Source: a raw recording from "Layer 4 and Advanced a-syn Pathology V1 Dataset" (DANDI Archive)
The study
Alpha-synuclein preformed fibrils, which seed Lewy-like aggregates, were injected into mouse primary visual cortex (V1). Neuronal calcium was then imaged in living mice, in layer 4 at 3-6 months and, in Thy1-jRGECO1a mice such as this one, at an advanced stage (11-13 months).

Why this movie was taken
It is one of many recordings collected to follow V1 activity, not chosen for its content. It shows Thy1-jRGECO1a mouse 1226, 13 months after injection; the file does not say whether it received fibrils or was a control. The run is labelled DG, read as drifting gratings; stimulus times are not stored. Two-photon imaging of jRGECO1a, a red calcium indicator in excitatory neurons that brightens when they fire; it does not label aggregates. Left: fluorescence, fixed contrast. Right: same field, dF/F against each pixel's 30th percentile in the clip, 0% (black) to +41% (white); fine speckle is noise, embossed edges are tissue motion. The clip covers 0-59.6 s in 150 frames, 0.4 s apart, each averaging 4 raw frames (170-769 of 1500, at 10 Hz), rigidly aligned and smoothed in time and space, so brief events are blurred. Bleaching is uncorrected. Scale not recorded; the view may be rotated or mirrored.

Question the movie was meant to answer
How does calcium fluorescence in this V1 field behave over about a minute of a visual stimulation run, and where and when, if at all, does it change?

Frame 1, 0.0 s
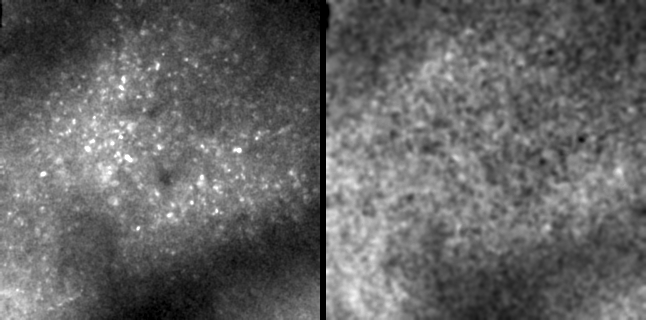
This is living V1 from an old mouse, where excitatory neurons carry jRGECO1a. When a neuron fires, calcium enters through voltage-gated channels, binds the sensor and brightens it. Gratings normally drive subsets of orientation-tuned cells through thalamic and recurrent cortical input, while inhibition keeps the responses sparse. The run asks whether this tissue still responds, 13 months after an injection that may or may not have seeded alpha-synuclein.

Few clear cell bodies stand out. Most signal comes from diffuse neuropil, the mesh of dendrites and axons, with a few thin processes running through it. The many compact bright puncta could be processes cut in cross-section, but many are probably lysosomal deposits of indicator, which are bright but respond poorly to calcium [PMC4846379, PMC6181368], or lipofuscin in an aged brain; they are not evidence of aggregates. The broad dark bands are probably shadows of overlying vessels, and the small dark spot near the centre may be a vessel in cross-section.

The neuropil sits roughly 17% above its own low baseline on average, most strongly in a patch on the side away from the thin process and next along the flank beside the lower shadow, with no discrete cell lit. So broad an elevation could be diffuse shared activity, but unbleached indicator early in the clip, or a slightly different focal depth, would look the same.

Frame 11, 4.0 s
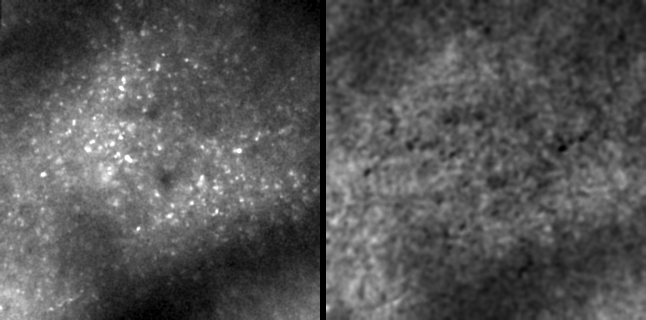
The neuropil is settling toward its low baseline, and no neuron visibly fires as a discrete unit. The diffuse signal falls by about 4 to 5% over these 4 s, at much the same relative rate in bright neuropil and in the vessel shadows, and a little more in the patch away from the thin process, which still stays raised with the flank beside the lower shadow. Many dendrites and axons could share a waning calcium load, as pumps and exchangers clear calcium after a spell of population activity. In Thy1-jRGECO1a neurons of V1 the signal halves within about 0.2 s of the last response peak [PMC6181368], so a slower fall would need input that tapers off rather than stops at once.

A fall this uniform fits bleaching at least as well, since activity need not dim the shadows in proportion. From about 2.4 to 2.8 s, the thin process and several bright puncta also turn dark against their own baseline, with embossed edges, while the whole field shifts by a fraction of a punctum's width. That is slight tissue movement, not silenced cells. Nothing here identifies a grating response.

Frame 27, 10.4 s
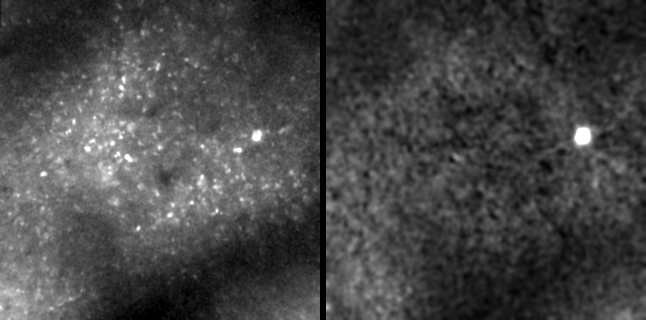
A single excitatory neuron, probably a small or grazed soma, takes on a large calcium load while its neighbours stay quiet. It begins to brighten at 5.6 to 6.0 s beside the thin process, exceeds the dF/F range by 6.4 s, and holds a plateau from about 8 s through 10.4 s, at nearly twice its resting brightness or more. The rise is not confined to the punctum there: it fills a rounded area more than twice as wide as a typical punctum, around and between two puncta that were visible before. That is about the size of a cell lighting up in another run from this mouse at the same age, if the magnification matches, and the enclosed puncta fit lysosomal deposits inside a cell body. A swollen neurite is possible but less likely.

jRGECO1a decays too fast for one brief burst to last over 4 s, so calcium is probably being replenished by repeated spiking or a prolonged depolarisation; impaired clearance is also possible. A focal shift is unlikely, because nearby puncta do not brighten with it. Grating drive and spontaneous firing cannot be separated here, nor can pathology be inferred.

The neuropil keeps dimming apart from a pause of about 1% near 7.2 s, so this cell's activity is not part of a strong population-wide rise.

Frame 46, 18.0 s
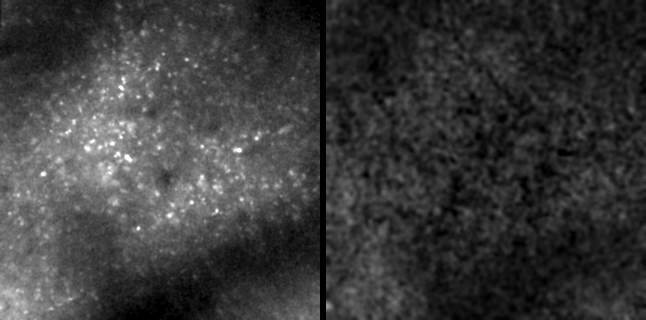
The active neuron ends its calcium event and returns close to baseline, roughly 11 to 12 s after it began. Its bright area shrinks between 10.4 and 12.0 s and then holds at a shoulder to about 13.2 s, so drive probably weakened, then persisted. The signal then drops steeply, leaving dF/F saturation only after about 14.4 s, fading to a streak at 15.6 s, with almost nothing left by 17.6 to 18.0 s. From the shoulder, the excess halves in a little over a second, slower than the indicator alone in Thy1-jRGECO1a neurons (0.1 to 0.2 s) [PMC6181368]; temporal smoothing adds to this, but firing probably tapered rather than stopped at once. Clearance therefore works here, making lasting calcium overload unlikely, though slowed extrusion cannot be excluded because saturation hides the peak.

What remains are two small puncta in line with the thin process, the same ones seen before the event. Because the lit area had extended well beyond them, they are probably indicator deposits within the cell or processes crossing it, and a soma remains a better reading than a varicosity.

No other neuron joins in. The neuropil fades further without a discrete pulse, as expected from waning shared activity, bleaching or both.

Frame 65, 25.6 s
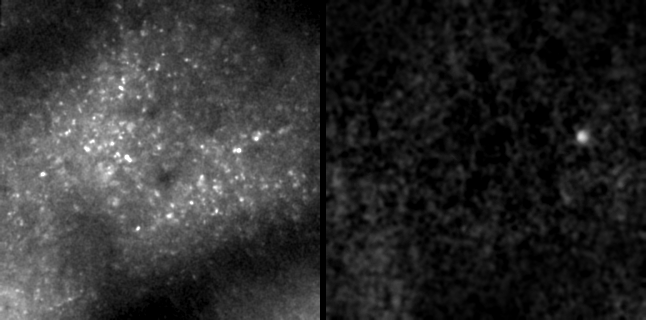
The neuron beside the thin process takes on calcium again, about 6 s or more after its first event had faded. It stays near baseline through 24.0 s, starts to rise at 24.4 s as a faint streak, and by 25.6 s is a compact, bright spot, while the neuropil and other puncta do not rise with it. Renewed spiking or local depolarisation would open voltage-gated channels and refill the cell. The rise has the same centre as the first event and again spreads into the area around the puncta rather than sharpening them, as expected if cytosolic calcium rises in one cell body. Recurrence suggests an excitable or strongly driven cell, whether or not gratings are the cause.

Movement is a weak rival: weak embossing appears at 24.4 s and the process beyond the puncta looks fainter at 25.6 s. A focal shift could bring a bright structure into the plane, but a shift large enough to do that should also change neighbouring puncta, which stay as they were.

The neuropil sinks further, with no shared activity pulse.

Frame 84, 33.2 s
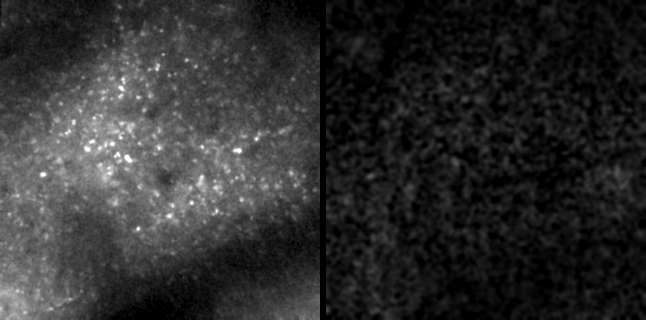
The neuron beside the thin process finishes a second, shorter calcium event, then shows a weaker one. Its signal peaks around 26.8 s, is much lower by 28.0 s and has gone by 29.6 s. A small flicker at 30.4 to 30.8 s, less than half the size of the second event, is lost by 32.0 s; its bright part is offset with a dark edge, so displacement shapes it, but the summed signal over the whole cell also rises, so some calcium entry is likely. Decay over a few seconds or less fits a brief burst followed by extrusion, unlike the longer first event, which probably needed sustained drive. The process beyond the cell is visible again at 28.0 s while the cell is still raised, which weakens a focal shift as the cause.

The whole field, sinking until now, brightens by about 4% from 30.8 s, peaks near 31.6 s, and has lost over half of that by 33.2 s. Bleaching cannot produce a rise, so many neurites may briefly share weak input. Yet the bright puncta brighten at least as much as the neuropil around them, whereas in other grating runs of this study clear neuropil rises mostly leave such puncta nearly unchanged. A small focal shift, or a change in illumination, is therefore at least as likely. Cell and neuropil are not clearly coupled, and no grating timing is stored.

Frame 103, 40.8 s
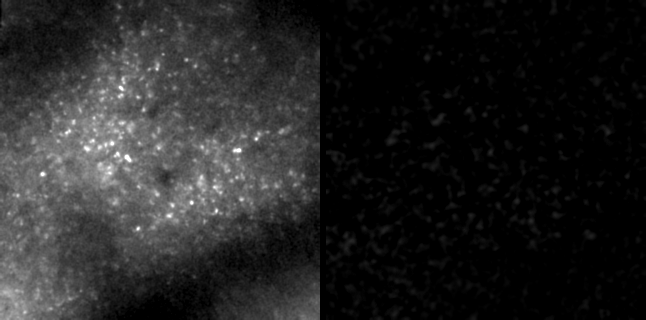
The network settles into its quietest stretch so far, with no neuron or neurite showing a discrete calcium event. The neuropil's faint shared signal drains mostly between 33.2 and 36.8 s, then stays near or below its low baseline through 40.8 s; the remaining specks change from frame to frame and are noise. Low synaptic and spiking input to these neurites, with calcium pumped back to rest, would give this picture. Bleaching may contribute, and because dF/F below 0% is black, a continuing decline or small responses could be hidden.

The neuron beside the thin process also stays silent, although its puncta and the process remain in view, so its quiet is not simply loss from the focal plane. The tissue still jitters sideways, by as much as it did around the cell's earlier events, yet the cell does not brighten. Sideways movement alone therefore does not light it, which favours real calcium activity earlier, perhaps tied to arousal or movement of the mouse. If gratings were shown here, they evoked no visible response.

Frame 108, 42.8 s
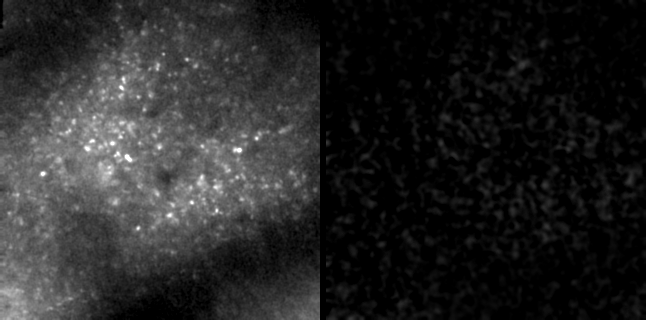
The network stays close to rest, with at most a weak, diffuse rise in neuropil calcium at the end and no discrete neuron or neurite event. A faint haze lingers from about 41.2 to 42.4 s along the flank beside the lower shadow, barely above the speckle. At 42.8 s, low signal then spreads more widely across the central neuropil and toward the side holding the thin process.

If real, it probably reflects many dendrites and axons receiving a little shared synaptic input or spiking, each adding too little calcium to stand out. Bleaching cannot produce a rise, but a slight tissue or focal shift could, and the wider increase rests on one frame, so it may not be the start of an event.

The neuron beside the thin process remains silent although its puncta are still in view, so any diffuse input has not visibly recruited it. This is too weak to call a grating response.

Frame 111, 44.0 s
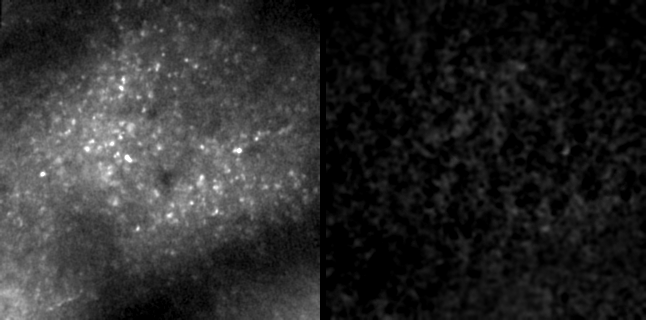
The whole field brightens briefly, extending the faint rise at 42.8 s, but whether the neuropil was active is uncertain. The signal builds at 43.2 s, peaks at 43.6 s at about 4% above its level just before, then partly falls by 44.0 s while staying patchily raised. Many dendrites and axons receiving modest synaptic input or spiking together could produce this, with extrusion and reduced drive ending it. Its persistence over several frames makes it more than single-frame noise, and bleaching cannot explain it.

Tissue movement is a strong rival. As the haze builds, the field shifts slightly, several puncta turn dark against their own baseline, and a tiny bright crescent, flanked by dark, appears beside the bright punctum near the thin process, whose double shape also changes. This embossed pair fits displacement better than local calcium entry. The relative rise is largest in the lower vessel shadow, about twice that in the central neuropil, although little in-focus neuropil is visible there. That fits a shifted vessel edge or out-of-focus fluorescence better than calcium in the imaged neurites.

The neuron beside the thin process does not respond, no other soma or neurite shows a convincing discrete event, and a grating response cannot be identified.

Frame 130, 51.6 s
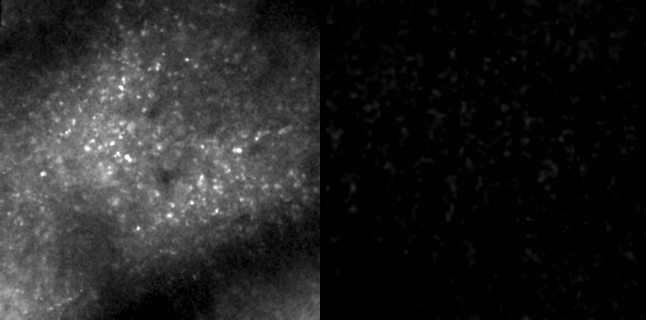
The brief field-wide rise ends and the network returns to rest. Most of the diffuse signal is gone by 45.2 s, lingering longest in the tissue between the thin process and the lower shadow, and only speckle remains by 46.4 s. A fall within 1 to 2 s is too fast for bleaching alone but fits a brief spell of input that stops, after which extrusion restores resting calcium. Tissue settling back after a small shift would look the same, and the tiny bright edge near the thin process also fades, by 48.0 s.

Afterwards the network stays quiet. Slight haze at 48.0 s, a faint oblique line at 50.4 s and a weak patch at 51.6 s do not persist, so none counts as an event. The neuron beside the thin process, its puncta still in view, has now been silent for about 20 s. Its earlier activity was therefore episodic, with no regular rhythm that might suggest repeated visual drive.

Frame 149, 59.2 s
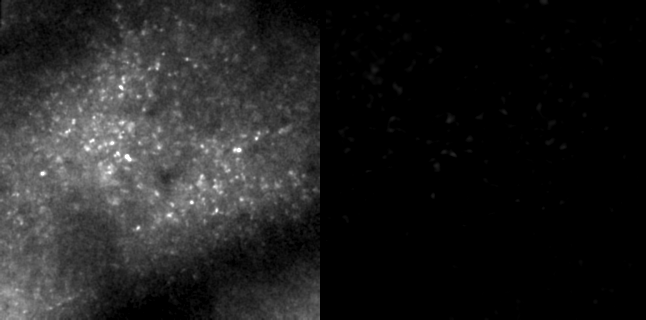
The network stays at rest, with no neuron or neurite showing a discrete calcium event. Above-baseline signal thins from 51.6 s until the field is almost empty at 58.0 s. The few specks at 59.2 s, mostly on the flank away from the thin process, are no stronger than the flicker between frames and come as the tissue shifts slightly, from about 58.4 s. The neuron beside the thin process stays silent although its puncta and the process remain in view, so its quiet now spans nearly 30 s.

Most of the tissue now sits at or below its own low baseline. Such a slow sink, with no preceding activity to decay from, suggests bleaching or gradual focal drift as well as low synaptic and spiking input. Over the clip the bright puncta have dimmed too, by about 15% against 20% for the neuropil around them; if many are calcium-insensitive deposits, much of the decline was not activity. Small responses could also be hidden below 0%.

Overall, activity was sparse and irregular: episodic events in one neuron and weak, movement-confounded brightening of the field. Three other grating runs of this study show the neuropil pulsing about every 4 s, probably at the stimulus pace; no such rhythm can be established here. With few somata in view and no stimulus times, this shows neither lost visual responsiveness nor pathology.

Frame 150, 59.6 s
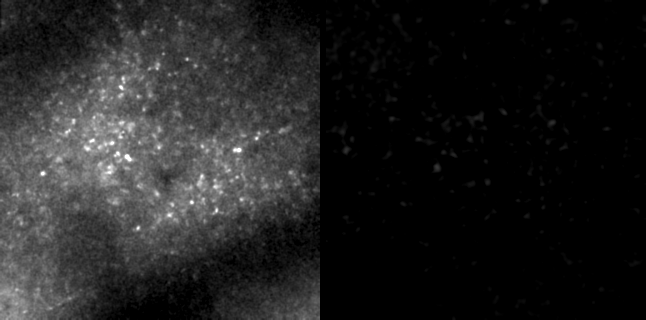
The network stays at rest in this last 0.4 s, and no neuron or neurite shows a discrete calcium event. Faint specks become slightly more numerous across the central neuropil and the flank away from the thin process, but they are scattered, barely above baseline and little larger than the flicker seen between earlier quiet frames. A very weak shared input to dendrites and axons could do this. Noise is the simpler reading, since one frame cannot show a rise that lasts, and smoothing in time has no later frames to average with at the end of the clip. Tissue movement may add to it: the field has just shifted slightly, since about 58.4 s, and stays displaced, which would leave thin bright edges beside puncta.

The neuron beside the thin process stays silent with its puncta and the process still in view. The clip therefore ends without a resolved response, and this interval says nothing new about visual drive or pathology.

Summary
Excitatory neurons in V1 turn synaptic input into spikes and depolarisation, which let calcium in; pumps and exchangers then restore rest. In this field, calcium stayed mostly low and events were sparse.

The neuropil, the mesh of dendrites and axons, started about 17% above its own baseline (0 s) and dimmed by about 20% over the minute, fastest early on. Bright puncta that are probably calcium-insensitive dimmed too, by about 15%, so bleaching or focal drift probably explains much of this, with waning activity possible for the rest. One neuron beside a thin process, probably a small or grazed soma enclosing two puncta, brightened from 5.6–6.0 s, saturated the dF/F display from 6.4 s to about 14.4 s, and was nearly back to rest by 18.0 s. It brightened again from about 24.4 to 29.6 s, flickered at 30.4–30.8 s, then stayed silent. The whole field brightened by about 4% around 31.6 s and again around 43.6 s, gone by about 34 and 46 s; movement or focus may explain part or all of both. The network was then quiet to 59.6 s.

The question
The movie answers partly. It shows where and when fluorescence changed: a broad decline, clear between 0, 18.0 and 40.8 s; strong, local events in one neuron, brightest at about 8–11 s and 26.8 s; and two weak field-wide rises, peaking near 31.6 and 43.6 s. The field was nearly silent at 40.8 and 59.6 s.

It does not show whether gratings drove any of this. Stimulus times are missing. In three other grating runs of the dataset the neuropil pulses about every 4 s, with an amplitude of roughly 2–3%, and a spontaneous run lacks this rhythm; here any 4 s component is about 0.4%, and about 0.2%, no stronger than neighbouring frequencies, once the two large rises are left out. The two rises lie 12 s apart, which would suit such a pace, but two events cannot establish it. Another run from this mouse at the same age also lacks a clear rhythm. Few somata were in view, movement and bleaching remain rivals, and treatment is unknown, so neither lost responsiveness nor an effect of alpha-synuclein can be inferred.

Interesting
1. One neuron held high calcium for about 8 s, recovered, then repeated a shorter event. This could mean repeated spiking, a local dendritic event or slow extrusion. I am fairly confident that calcium rose, since the lit area was soma-sized, neighbouring puncta did not brighten, and equal sideways movement later did not light it; I am unsure of the cause. Unsmoothed frames, a z-stack of the cell and process, and a co-expressed calcium-insensitive fluorophore would test this.

2. The two field-wide rises may not be neuropil activity. At 31.6 s the puncta brightened at least as much as the neuropil, unlike in most clear neuropil rises of other grating runs, and at 43.6 s the lower vessel shadow rose about twice as much as the central neuropil. Shared input linked to arousal or locomotion remains possible, with low confidence. Pupil and running records, stimulus times and a structural channel for motion would help.

3. Many bright puncta kept their places and showed no independent calcium events. They may be indicator-filled lysosomes, known for jRGECO1a in cortex [PMC4846379, PMC6181368], or lipofuscin rather than active boutons; confidence is moderate. Spectral or lifetime imaging, followed by LAMP1 staining, would distinguish these. Phospho-synuclein staining in the same tissue would test separately for any link to aggregates.

